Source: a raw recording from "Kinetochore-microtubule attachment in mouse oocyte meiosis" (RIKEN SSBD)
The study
The authors ask how the stability of kinetochore-microtubule attachments is regulated in space and time during meiosis I in mouse oocytes, including the roles of Aurora B/C kinase and of the stretching of bivalents (paired homologous chromosomes).

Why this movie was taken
It is one of a set of live recordings of oocytes linked to treatment with AZD1152, an Aurora B/C inhibitor. The archive says the drug was added 3 h after nuclear envelope breakdown, but the frame of addition is not recorded and the set may include untreated controls, so treatment here is unsure. It is one of two recordings in the session, probably consecutive parts. Left: confocal fluorescence, maximum projection of 17 planes 1.5 µm apart; green is mEGFP-CENP-C (kinetochores), magenta is H2B-mCherry (chromosomes). Right: transmitted light, middle plane only. Field 30 µm, 0.119 µm per pixel. 43 frames about 5.07 min apart, 0 to 212.8 min from the first frame, whose stage is not recorded; one frame is missing and black. Projection hides depth. Images are smoothed with fixed contrast per channel; bleaching is uncorrected. Jumps of the whole field are probably microscope re-centring. The recording was not chosen for its content and may be uneventful.

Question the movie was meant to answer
How do the chromosomes and their kinetochores change in position, shape and arrangement over the recording, and is any change in behaviour visible that could relate to Aurora B/C inhibition?

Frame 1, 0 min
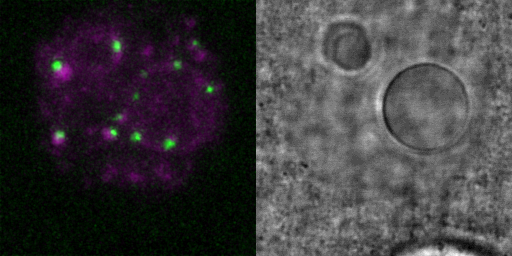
This mouse oocyte is preparing for its first meiotic division. Its 20 bivalents are pairs of homologous chromosomes held together by crossovers and cohesin, and each homologue's two sister kinetochores normally act as one unit. After nuclear envelope breakdown, microtubules organise into a spindle without centrioles. Kinetochores attach, and pulling toward opposite poles stretches each bivalent. Aurora B/C kinase destabilises attachments by phosphorylating kinetochore proteins, which permits error correction; stretching is thought to move kinetochores away from the kinase and so favour stable attachment. AZD1152 tests this control.

The oocyte appears still to be in prophase I, with an intact germinal vesicle. H2B fills a rounded territory about 22 µm across, as decondensed chromatin in a nucleus would, and no individual bivalents can be made out. The large smooth sphere, about 10 µm wide, is the nucleolus, and the smaller body is probably a second one. CENP-C marks only about a dozen foci, far fewer than 40 homologous kinetochores, so many centromeres are probably clustered, several beside dense H2B patches that resemble pericentromeric chromocentres. Some foci lie along the nucleolar edge, although projection could contribute to that overlap. If the archive's timing applies, AZD1152 has not yet been added, making this a pre-treatment state.

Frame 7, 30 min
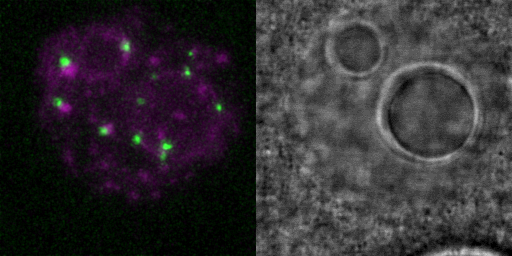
The oocyte remains in prophase I: the germinal vesicle is intact, both nucleoli keep their size and sharp outlines, and H2B shows no bivalents condensing. A rounded gap in H2B matches the smaller body, supporting its identity as a second nucleolus.

The chromatin is nevertheless mobile. Most CENP-C foci roughly keep their arrangement, but one faint focus with its H2B patch travels past a brighter neighbour along the lower side of the large nucleolus, ending beside the brightest focus there. This projected shift of about 6 to 7 µm relative to that neighbour is gradual over the half hour. A nearby focus instead moves away and then partly back. Because the two nucleoli keep their spacing, rotation of the whole nucleus explains this poorly. In other mouse oocytes, cytoplasmic actin and microtubules shake the nucleus and stir chromatin; a similar force probably acts here. Without a spindle, these movements cannot reflect kinetochore attachment or its response to AZD1152.

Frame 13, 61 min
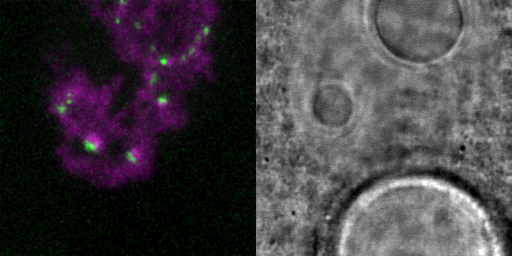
The oocyte appears to be leaving prophase arrest: its chromatin is condensing and drawing away from the nuclear periphery, probably as Cdk1 activity rises. The H2B territory stays rounded until 41 min, becomes lobed by 51 min, opens gaps by 56 min and by 61 min is deeply cleft, its chromatin gathered around the two nucleoli. The cleft at 61 min is as free of cytoplasmic granules as the germinal vesicle interior was at 0 min, so the envelope, although unlabelled, is probably still closed and the chromatin is contracting inside it. The large nucleolus remains sharp and about 10 µm wide, so its disassembly has not visibly started; the smaller one may be narrowing, from about 5.5 to 4.9 µm.

Between 51 and 61 min the nucleoli swing around each other by roughly 80° and move several micrometres apart, which field re-centring cannot explain. Cytoplasmic forces, or tension in the contracting chromatin, probably drag them. Some CENP-C clusters resolve into smaller foci, including a string along the large nucleolus, suggesting that clustered centromeres are separating.

No bivalents or spindle-like arrangement are visible yet. With breakdown still to come, drug addition 3 h after it would fall beyond the end of this recording.

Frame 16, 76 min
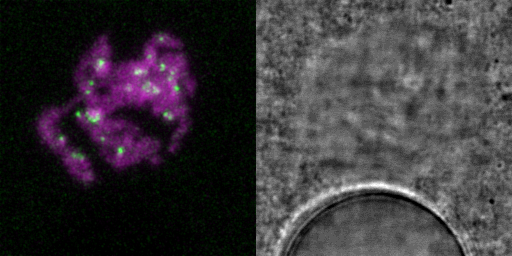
The oocyte is now taking its nucleoli apart while its chromatin compacts, a step Cdk1 probably drives. The smaller nucleolus shrinks from about 5 to 4 µm by 66 min and is gone by 71 min. The large one, about 10 µm wide at 66 min, is nearer 8 µm and fainter at 71 min and has vanished by 76 min. Defocus alone is unlikely, because the H2B shell around it also collapses into a dense mass.

CENP-C foci that ringed the large nucleolus at 71 min end up scattered through that mass, so centromeres probably lose their nucleolar anchor. Other clusters loosen, one into a rosette of small foci around a dense H2B patch, leaving roughly 25 clearly resolvable foci, still fewer than 40. H2B draws into thick strands, but separate bivalents are not clear.

The unlabelled envelope probably opens in this interval. At 71 min the gaps between chromatin lobes are still free of granules and bounded by a faint curved edge. By 76 min the chromatin has drawn in from about 25 to 20 µm across, and the region it vacated is becoming grainier, as if cytoplasm were entering. No spindle-like order is visible.

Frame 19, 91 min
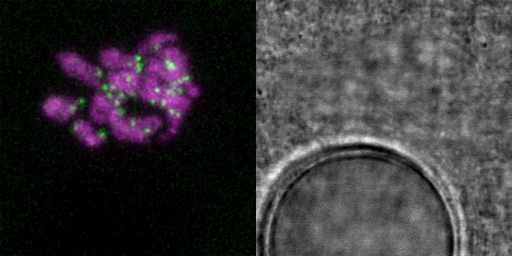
The oocyte is resolving its chromatin into individual bivalents and entering early prometaphase. By 86 min H2B has separated into short, thick bodies at the margin, clearer by 91 min, while its overall extent shrinks from about 17 to 13.5 µm along one axis. Condensation is probably driven by Cdk1 and condensin. Granular cytoplasm comes closer to the chromosomes, fully so on one side by 86 min, which supports envelope breakdown a few minutes earlier, probably around 71 to 76 min.

Centromeres also leave their last large cluster. The rosette persists at 81 min but is dispersed by 86 min, and about 30 CENP-C foci now lie mostly at chromosome ends or edges, as expected for telocentric mouse chromosomes. One marginal bivalent probably shows its two homologous kinetochores at opposite ends, roughly 3 µm apart at both 86 and 91 min, so no progressive stretching is visible.

Several outer bodies point their kinetochores inward, and foci border a central gap. Early microtubules may be gathering them, as in other mouse oocytes, but the gap predates this arrangement and tubulin is unlabelled. No bipolar order is visible.

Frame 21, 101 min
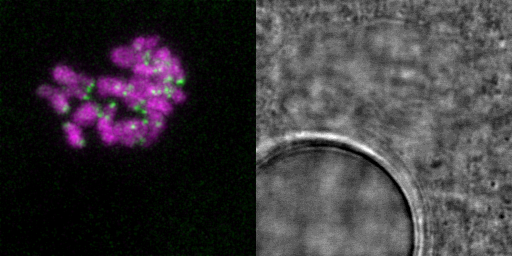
The oocyte is still sorting its bivalents in early prometaphase. They keep compacting into short rods with clearer separations, especially on the open side, but the group stays about 17 to 18 µm long, so no further gathering is visible. A tight CENP-C cluster in the dense part at 91 min has loosened into smaller foci by 96 min.

The marginal bivalent with paired end kinetochores turns by roughly 30°, mostly by 96 min. Its kinetochores stay about 3 µm apart, with no sign of stretching; tilt in depth could hide a small change. Probably its attachments are absent, lateral or not yet under opposing pull.

Several neighbours keep arms outward and CENP-C foci inward, and foci still ring the shrinking central gap. This fits chromosomes arranged around a young microtubule mass, as in other mouse oocytes, though bright foci on outer edges show the pattern is incomplete. No bipolar axis is evident, so Aurora B/C inhibition cannot be judged.

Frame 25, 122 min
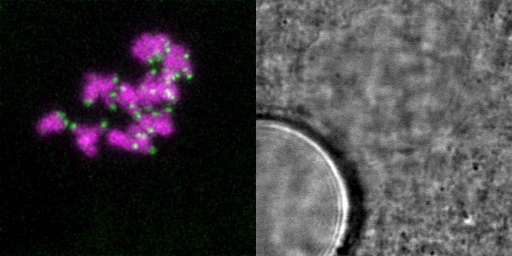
The oocyte is loosening its bivalents into open chains that line elongated gaps, as expected when early microtubules push and pull on them in prometaphase. The group lengthens from about 17.5 to 20.5 µm without widening, partly because one marginal bivalent moves outward, and the compact mass splits into irregular rows from 111 min. More CENP-C foci now face the gaps.

The marginal bivalent reorients sharply. Its kinetochores stay about 3 µm apart at opposite ends through 111 min; by 117 min it has jumped roughly 3 µm outward from its neighbours, and its foci lie only about 1.5 µm apart in projection. At 122 min both face the group, with the arms outward. Lateral attachment plus motors pushing on the arms could explain this, though tilt in depth could account for the shortening. A neighbouring V-shaped body carries foci at both inner tips, about 3.5 µm apart and slightly ahead of the H2B, which hints at local pulling, unless two bivalents overlap.

No bipolar axis has formed, so neither sustained stretching nor a drug effect can be judged.

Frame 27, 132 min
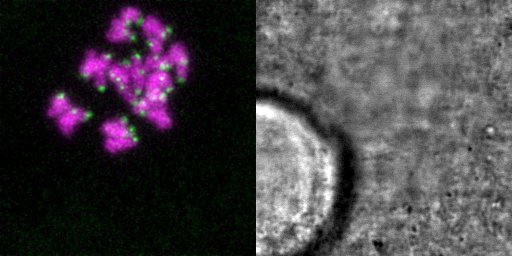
The oocyte is breaking its bivalent chains into separate bodies and spreading them around a common centre, still without a bipolar axis. The group becomes less elongated, about 18 by 15 µm after 20 by 13 µm at 122 min. In other mouse oocytes microtubules first form an apolar ball and bivalents move along its surface (PMC12457643); motors pushing on chromosome arms probably add to this spread.

A lower pair of H2B bodies shows it best. Still joined to the main group at 127 min, it lies 1 to 2 µm away by 132 min and has turned, lining up its CENP-C foci on the inner side with arms outward. The upper arc also splits into distinct bodies.

The V-shaped body joins the marginal bivalent by 127 min, and its tip foci narrow from about 3.5 to 2 µm. The local pulling I suggested was therefore not sustained, unless tilt shortened the spacing or one focus belongs to the neighbour. Such unstable arrangements suit normal early prometaphase and show no specific effect of Aurora B/C inhibition.

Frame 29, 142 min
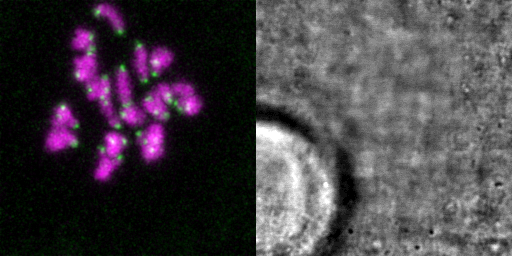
The oocyte is spreading its bivalents in both directions while a few inner ones come to share an orientation. The chromosome group grows from about 18 by 15 µm to 21 by 18.5 µm and its dense core opens. Expansion along both axes fits bivalents carried on the surface of a growing microtubule mass, as in other mouse oocytes, better than a spindle that is elongating, although tubulin is unlabelled.

Three slender H2B rods stand out, each with CENP-C at or near both ends and all roughly parallel. The central rod's foci are about 4.4 µm apart, but a spacing near 4.3 µm was already discernible at 132 min, so it was exposed rather than newly stretched. A neighbouring rod, distinct by 142 min, spans about 4 µm. These spacings exceed the marginal bivalent's earlier 3 µm and may reflect some opposing pull.

Order remains partial. A bivalent at the far end lies oblique and curved, some outer bodies still point arms outward, and no plate has formed. One lower body carries a focus about 1 µm ahead of its H2B, toward its neighbours, suggesting local pulling. Such mixed attachment fits normal prometaphase and shows no specific sign of Aurora B/C inhibition.

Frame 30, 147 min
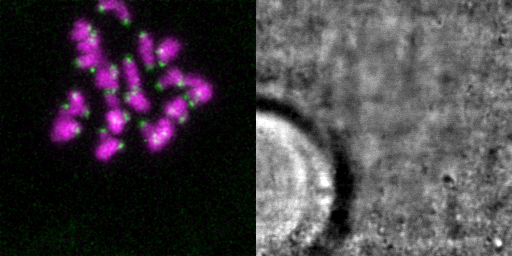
The oocyte takes no further step toward a shared axis; its bivalents are still being rearranged individually. The group stays about 19 µm wide, but its length cannot be judged because the far bivalent now lies on the edge of the imaged field. The neighbouring rod's end kinetochores are about 3.9 µm apart after 4.2 µm, a difference that slight tilt would explain. The central rod now touches the body beneath it, so its lower CENP-C focus is ambiguous and its spacing lies somewhere between about 3.4 and 4 µm. The third rod loses its clear outline, its lower end probably overlapped by a neighbour. Opposing pull therefore shows no clear gain or loss.

Elsewhere, a crowded cluster separates into two bodies, one with CENP-C foci at opposite ends about 2.5 µm apart. Two lower bodies taper toward leading foci, which suggests that microtubules are pulling these kinetochores locally.

Individual bivalents that keep changing place and orientation are expected in normal mouse prometaphase, when Aurora B/C permits correction, so nothing here indicates inhibition.

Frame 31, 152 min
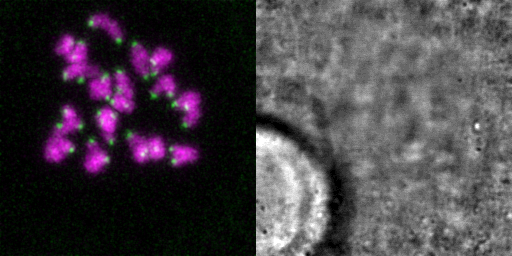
The oocyte is still reorienting bivalents one by one, without gathering them into a plate. The group now spans about 21.5 by 18.5 µm. The clearest change lies on the lower outer side. One bivalent, probably the body that lay between the outer arc and the lower mass at 147 min, moves roughly 4 to 5 µm outward relative to its neighbours. It now holds two CENP-C foci side by side, about 1.5 µm apart and facing inward, with arms outward. Both kinetochores may be engaged from the same side while motors push the arms outward, though an identity swap between frames is possible.

Signs of opposing pull remain uneven. The neighbouring rod keeps about 4 µm between its end kinetochores and the curved far bivalent widens from roughly 3.3 to 3.8 µm, while the central rod overlaps the body below it and cannot be measured reliably. A central lower body now tapers toward a leading focus, suggesting local pulling unless two bivalents overlap.

Such changeable orientation is expected when attachments are still being corrected, and gives no sign of Aurora B/C inhibition.

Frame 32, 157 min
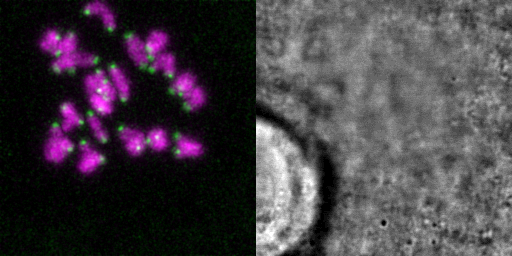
The oocyte is spreading its bivalents and separating those that overlapped, which makes a shared orientation easier to see. The group grows from about 21.5 to nearly 24 µm in its longest direction. The central rod now stands clear, with CENP-C at both ends about 4 µm apart, close to the 4.4 µm it showed at 142 min. The tapering central lower body resolves into a slender rod, its end foci about 3.4 µm apart, and a second body now beside the central cluster; the earlier taper was therefore probably two overlapping bivalents, not one under local pull.

These two rods and the upper neighbouring rod, still near 4 µm, lie roughly parallel. They may share opposing pull along a developing spindle axis, although tubulin is unlabelled. Order is still incomplete: the far bivalent stays oblique and narrows slightly, several outer bodies keep both kinetochores inward, and no plate has formed. Partial alignment fits normal prometaphase and does not indicate Aurora B/C inhibition.

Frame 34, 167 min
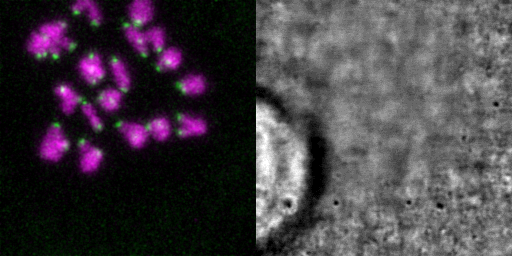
The oocyte is moving outer bivalents apart while a few inner ones keep a shared orientation. At the margin, two adjacent bodies separate, their centres going from about 2 to 4 µm apart. One now has both CENP-C foci on its inner end with its arms outward. In the upper group, another body swings outward by about 3 µm relative to its neighbour, its foci also trailing inward. Repeated across several bivalents, this fits motors pushing arms outward from a central microtubule mass that holds the kinetochores, although tubulin is unlabelled.

The crowded central cluster also splits by 167 min, exposing one bivalent with opposite end foci about 3 µm apart, roughly parallel to the two rods, and a rounder one whose orientation is unclear. The rods hold about 3.7 and 3.3 µm, slightly less than before, so opposing pull probably persists without progressive stretching. No plate has formed, as expected in normal prometaphase, and nothing indicates Aurora B/C inhibition.

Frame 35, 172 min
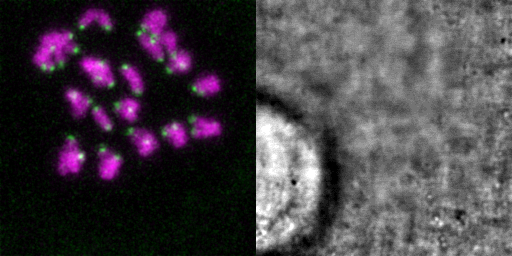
The oocyte is still resettling bivalents around a shared centre, and its inner rods are not stretching. The upper rod's end kinetochores go from about 3.6 to 3.3 µm apart as the rod bends, and those of the lower rod from about 3.4 to 2.6 µm. Weaker opposing pull could explain this, but a modest tilt in depth would shorten both just as well.

On the lower side, two touching bodies part, their centres going from about 2.8 to 3.7 µm apart. The outer one now shows both CENP-C foci on its inward end, arms outward, so kinetochores are probably held near the centre while motors push arms out. The rounder inner bivalent gains a focus leading its H2B, suggesting local pulling.

The bivalent I described as having opposite end foci now looks longer with at least three foci, so it is probably two overlapping bivalents. No plate has formed, and such fluctuating arrangements give no sign of Aurora B/C inhibition.

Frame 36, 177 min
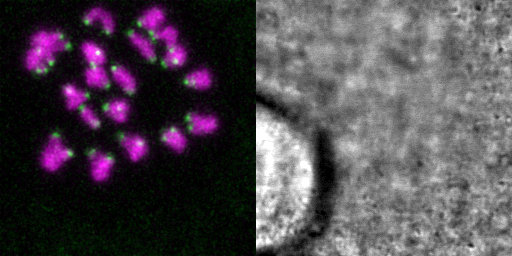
The oocyte keeps sorting overlapping bivalents into individually oriented ones, and the shortening I described for the inner rods does not continue. The upper rod straightens slightly and keeps its end kinetochores about 3.4 µm apart, while the lower rod stays near 2.6 µm, so there is no steady trend in the pull on them.

The longer inner body separates into two bivalents, supporting the earlier overlap interpretation. The lower one has CENP-C foci near opposite ends, about 2.9 µm apart, although its upper focus could belong to its neighbour. In the upper outer group, a rod with end foci about 4 µm apart now stands clear and roughly parallel to the inner rods. That spacing was similar at 172 min, so the rod is exposed, not newly stretched.

Most outer bivalents keep kinetochores inward and arms outward; one on the lower side tapers more toward its two leading foci, suggesting local pulling. Inward-facing kinetochores have become more consistent around the margin, from roughly two-thirds of outer foci at 142 min to almost nine-tenths now. No plate has formed, and this mixed orientation still does not distinguish Aurora B/C inhibition from normal prometaphase.

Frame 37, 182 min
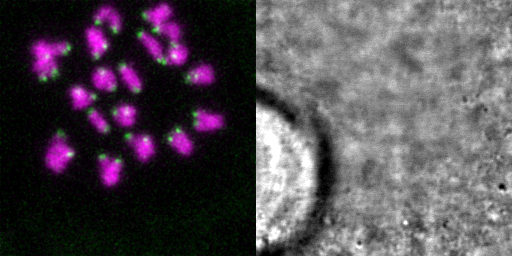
The oocyte separates another overlapping pair of bivalents, sending one outward while its kinetochores face inward. The upper body of the inner pair moves roughly 1.5 µm away from the inner group, and the two centres go from about 2.7 to 4.4 µm apart. Its two CENP-C foci stay about 1.5 µm apart but now trail on the inward end, so motors are probably pushing its arms outward while microtubules hold its kinetochores. The body left behind shows foci only about 2.2 µm apart, so the 2.9 µm I gave it probably used its neighbour's focus, unless it also tilted.

The far outer mass also opens into an L, with paired foci at both inward-facing ends, probably two overlapping bivalents. The inner rods hold near 3.4 and 2.7 µm, showing no new stretching. Inward-facing kinetochores around a loose ring, without a plate, fit the prometaphase stage before full bipolarity and show no specific sign of Aurora B/C inhibition.

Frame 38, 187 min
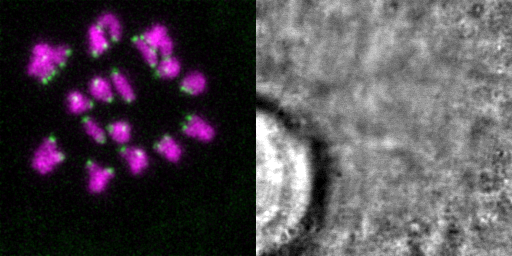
The oocyte packs outer bivalents side by side with their kinetochores still facing inward, while its inner rods lengthen slightly. The upper inner rod's end kinetochores go from about 3.3 to 3.7 µm apart and the lower rod's from about 2.7 to 3.1 µm. Opposing pull may have risen, but both values stay within or close to earlier ones and less tilt would look the same.

A lower outer bivalent changes more: its two inward CENP-C foci spread from about 1.9 to 2.6 µm as the H2B widens toward them, which suggests that its kinetochores are being drawn in diverging directions, unless tilt changed.

In the far L-shaped mass, the two ends close up, and at least four foci now line its inward face, supporting two adjacent bivalents. The upper outer bodies draw roughly 1.5 to 2 µm inward and overlap the rod there, so outward movement is reversible. The loose ring persists without a plate, as in early prometaphase, and shows no specific sign of Aurora B/C inhibition.

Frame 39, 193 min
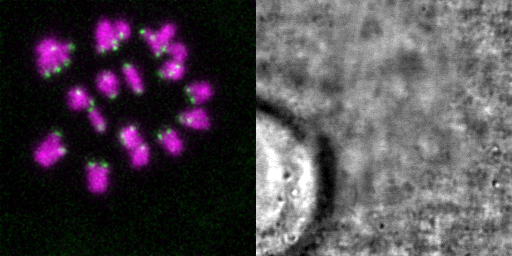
The oocyte keeps joining bivalents to a ring around an increasingly open centre, and the slight lengthening of its inner rods does not last. The upper inner rod's end kinetochores go from about 3.7 to 3.2 µm apart and the lower rod's from about 3.1 to 2.4 µm, while the lower outer bivalent's two inward CENP-C foci return from about 2.6 to 1.6 µm and its H2B loses the flared shape. The diverging pull I suggested was therefore brief, although tilt could contribute to each change.

The rounder inner bivalent moves away from the lower rod, by roughly 1.5 µm, and comes to touch an outer neighbour, their centres closing from about 3.8 to 2.5 µm. Two outer bivalents on the far side also draw about 2 µm closer, with kinetochores still inward, so bivalents probably slide around a microtubule mass as well as outward.

The absence of sustained stretching or a plate fits ongoing prometaphase; persistent stabilisation, as expected if Aurora B/C were inhibited, is not apparent.

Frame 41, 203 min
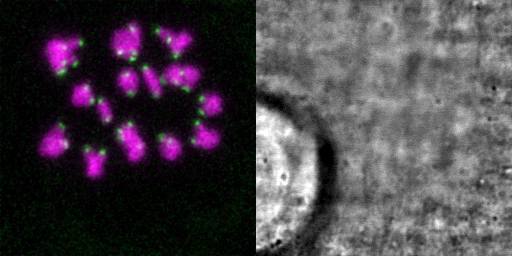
The oocyte is starting to draw paired kinetochores apart on several outer bivalents, probably as microtubules catch them from diverging directions. The clearest case is one of two neighbouring outer bivalents: its inward CENP-C foci stay about 1 µm apart through 198 min, then reach about 2.2 µm by 203 min, with H2B tapering after one of them. Its neighbour's foci widen from about 1.1 to 1.6 µm over the same step, and the lower outer bivalent becomes forked beneath its two foci. Turning in depth could contribute, and earlier spreading of this kind was brief.

The inner rods hold near 3.4 and 2.3 µm, so tension is not rising everywhere. The ring also shortens by about 2 µm roughly along the rods, partly because the lower outer bivalent moves inward, while its width barely changes. This might be early organisation around a spindle axis, or tilt.

If the envelope broke down at about 71 to 76 min and the archive's timing applies, AZD1152 would be added near 250 to 255 min and is still absent, so this is probably untreated prometaphase.

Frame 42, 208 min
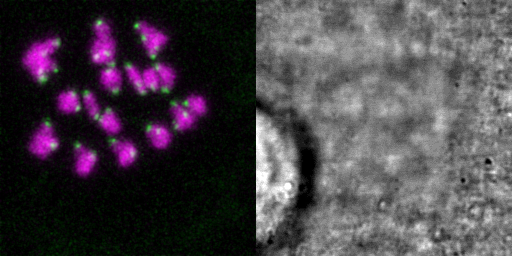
The oocyte is still letting individual bivalents slide and separate instead of drawing them into a plate. The elongated body on the lower side splits into two bivalents with centres about 4 µm apart. The inner one moves roughly 1.5 µm toward the centre, up to the lower rod, with its CENP-C foci leading, which suggests that microtubules are pulling its kinetochores inward. The crowded upper mass also resolves into two parallel bodies.

The two outer bivalents whose foci had spread now touch, their centres closing from about 3.9 to 2 µm. One seems to keep its wide spacing, but overlap makes pairing the foci unsure. The lower outer bivalent loses its fork, although its foci stay about 2 µm apart, so it probably turned.

The lower rod's end kinetochores go from about 2.3 to 3 µm apart, within their earlier range, while the upper rod holds near 3.5 µm, so neither shows sustained stretching. The ring barely shortens further, which weakens the early axis organisation I suggested, and nothing indicates Aurora B/C inhibition.

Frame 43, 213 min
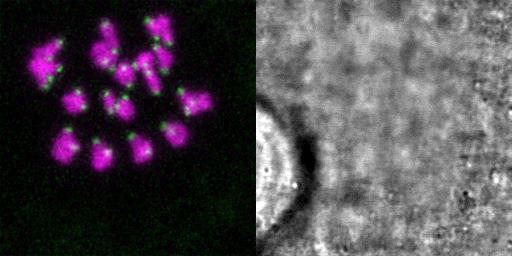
The oocyte ends the recording in prometaphase, still shuffling individual bivalents instead of aligning them. The inner body beside the lower rod slides another 1 µm or so, until it lies alongside that rod. Its CENP-C foci still lead inward, so the local microtubule pull I suggested probably continues. In the upper group, one of the two parallel bodies shifts to the upper rod's outer end, while the other moves about 2 µm outward toward its neighbours, although an identity swap is possible.

The lower rod's end kinetochores fall from about 3 to 2.1 µm apart; the upper rod probably stays near 3.5 µm, though overlap now obscures one end. The leftmost lower outer bivalent's foci also narrow, from about 2.8 to 2.2 µm. Weaker pull or tilt could explain both.

The group stays about 22 by 18 µm, with no plate. A little over two hours after probable breakdown, this fits prometaphase before opposing pull has become general. By the archive's timing, AZD1152 would come later, so this recording probably serves as the pre-treatment baseline.

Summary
Meiosis I requires the oocyte to condense its bivalents, release their centromeres from nuclear anchors and attach homologous kinetochores to opposite sides of an acentriolar spindle. This oocyte began in prophase I (0 min), with an intact germinal vesicle, two nucleoli and clustered centromeres, and stayed so for at least 30 min. Its chromatin condensed between about 41 and 76 min, at first inside a nucleus that still excluded cytoplasmic granules. The smaller nucleolus was gone by 71 min and the large one by 76 min, probably through Cdk1 activity. The unlabelled envelope probably broke down at about 71–76 min, when the chromatin drew together and granular cytoplasm began to close in. Bivalents became distinct by 91 min. From about 111 min the compact group opened into chains, then spread in both directions, from about 18 by 15 µm (132 min) to about 24 by 20 µm (177–182 min), into a loose ring. Most outer bivalents came to hold kinetochores inward and arms outward (roughly two-thirds of outer foci at 142 min, almost nine-tenths by 177 min), as if motors pushed arms away from a central microtubule mass. In other mouse oocytes bivalents move over an apolar spindle's surface toward its rim, forming a prometaphase belt (PMC12457643), which this ring may be. A few inner rods held kinetochores at opposite ends, 2–4.4 µm apart. No plate or anaphase occurred by 213 min.

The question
The movie answers it partly. The change in arrangement is clear: dispersed chromatin with clustered kinetochores (0 min), a compact mass of bivalents (101 min), then individually separated bivalents (152, 182 and 213 min). Attachment is only inferred, because tubulin is unlabelled. Kinetochore spacing rose and fell by less than 1 µm without sustained stretching, and tilt in depth could account for much of that. A companion oocyte in a recording of the same length, also beginning in prophase, had parallel bivalents 6–7 µm long about 2 h after losing its nucleoli, so this oocyte was slower to establish opposing pull.

It does not answer the Aurora B/C part. No abrupt or lasting change in behaviour suggests inhibition. If breakdown fell at about 71–76 min and the archive's timing applies, AZD1152 would be added near 250–255 min, after this recording ends. It is probably a pre-treatment baseline, or part of an untreated control, so its slow progress should not be put down to the drug.

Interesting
1. One centromere focus moved 6–7 µm relative to its neighbour along the large nucleolus during the first 30 min. Cytoplasmic forces may stir chromatin before breakdown. Confidence is moderate, since projection hides depth. Three-dimensional tracking with actin or microtubule inhibitors would test it.

2. CENP-C foci ringed the large nucleolus at 71 min and scattered once it vanished at 76 min, yet another cluster survived until 81 min. Nucleolar loss and chromatin condensation may therefore release centromeres separately. The order is fairly clear; the cause is a guess. A nucleolar marker, with Cdk1 or condensin perturbed, could separate the two.

3. Inner rods with opposite-end kinetochores coexisted with outer bivalents whose kinetochores faced inward (157–213 min). In other mouse oocytes bivalents in the inner part of the spindle equator stretch before outer ones (reported in PMC12457643), so opposing pull may depend on position. However, bivalents that look inner in projection may lie above or below the microtubule mass, and these rods were never strongly stretched. Confidence in the coexistence is good; in the explanation, low. Tubulin imaging and three-dimensional tracking of each bivalent would test it, ideally with cold-stable microtubule staining afterwards.

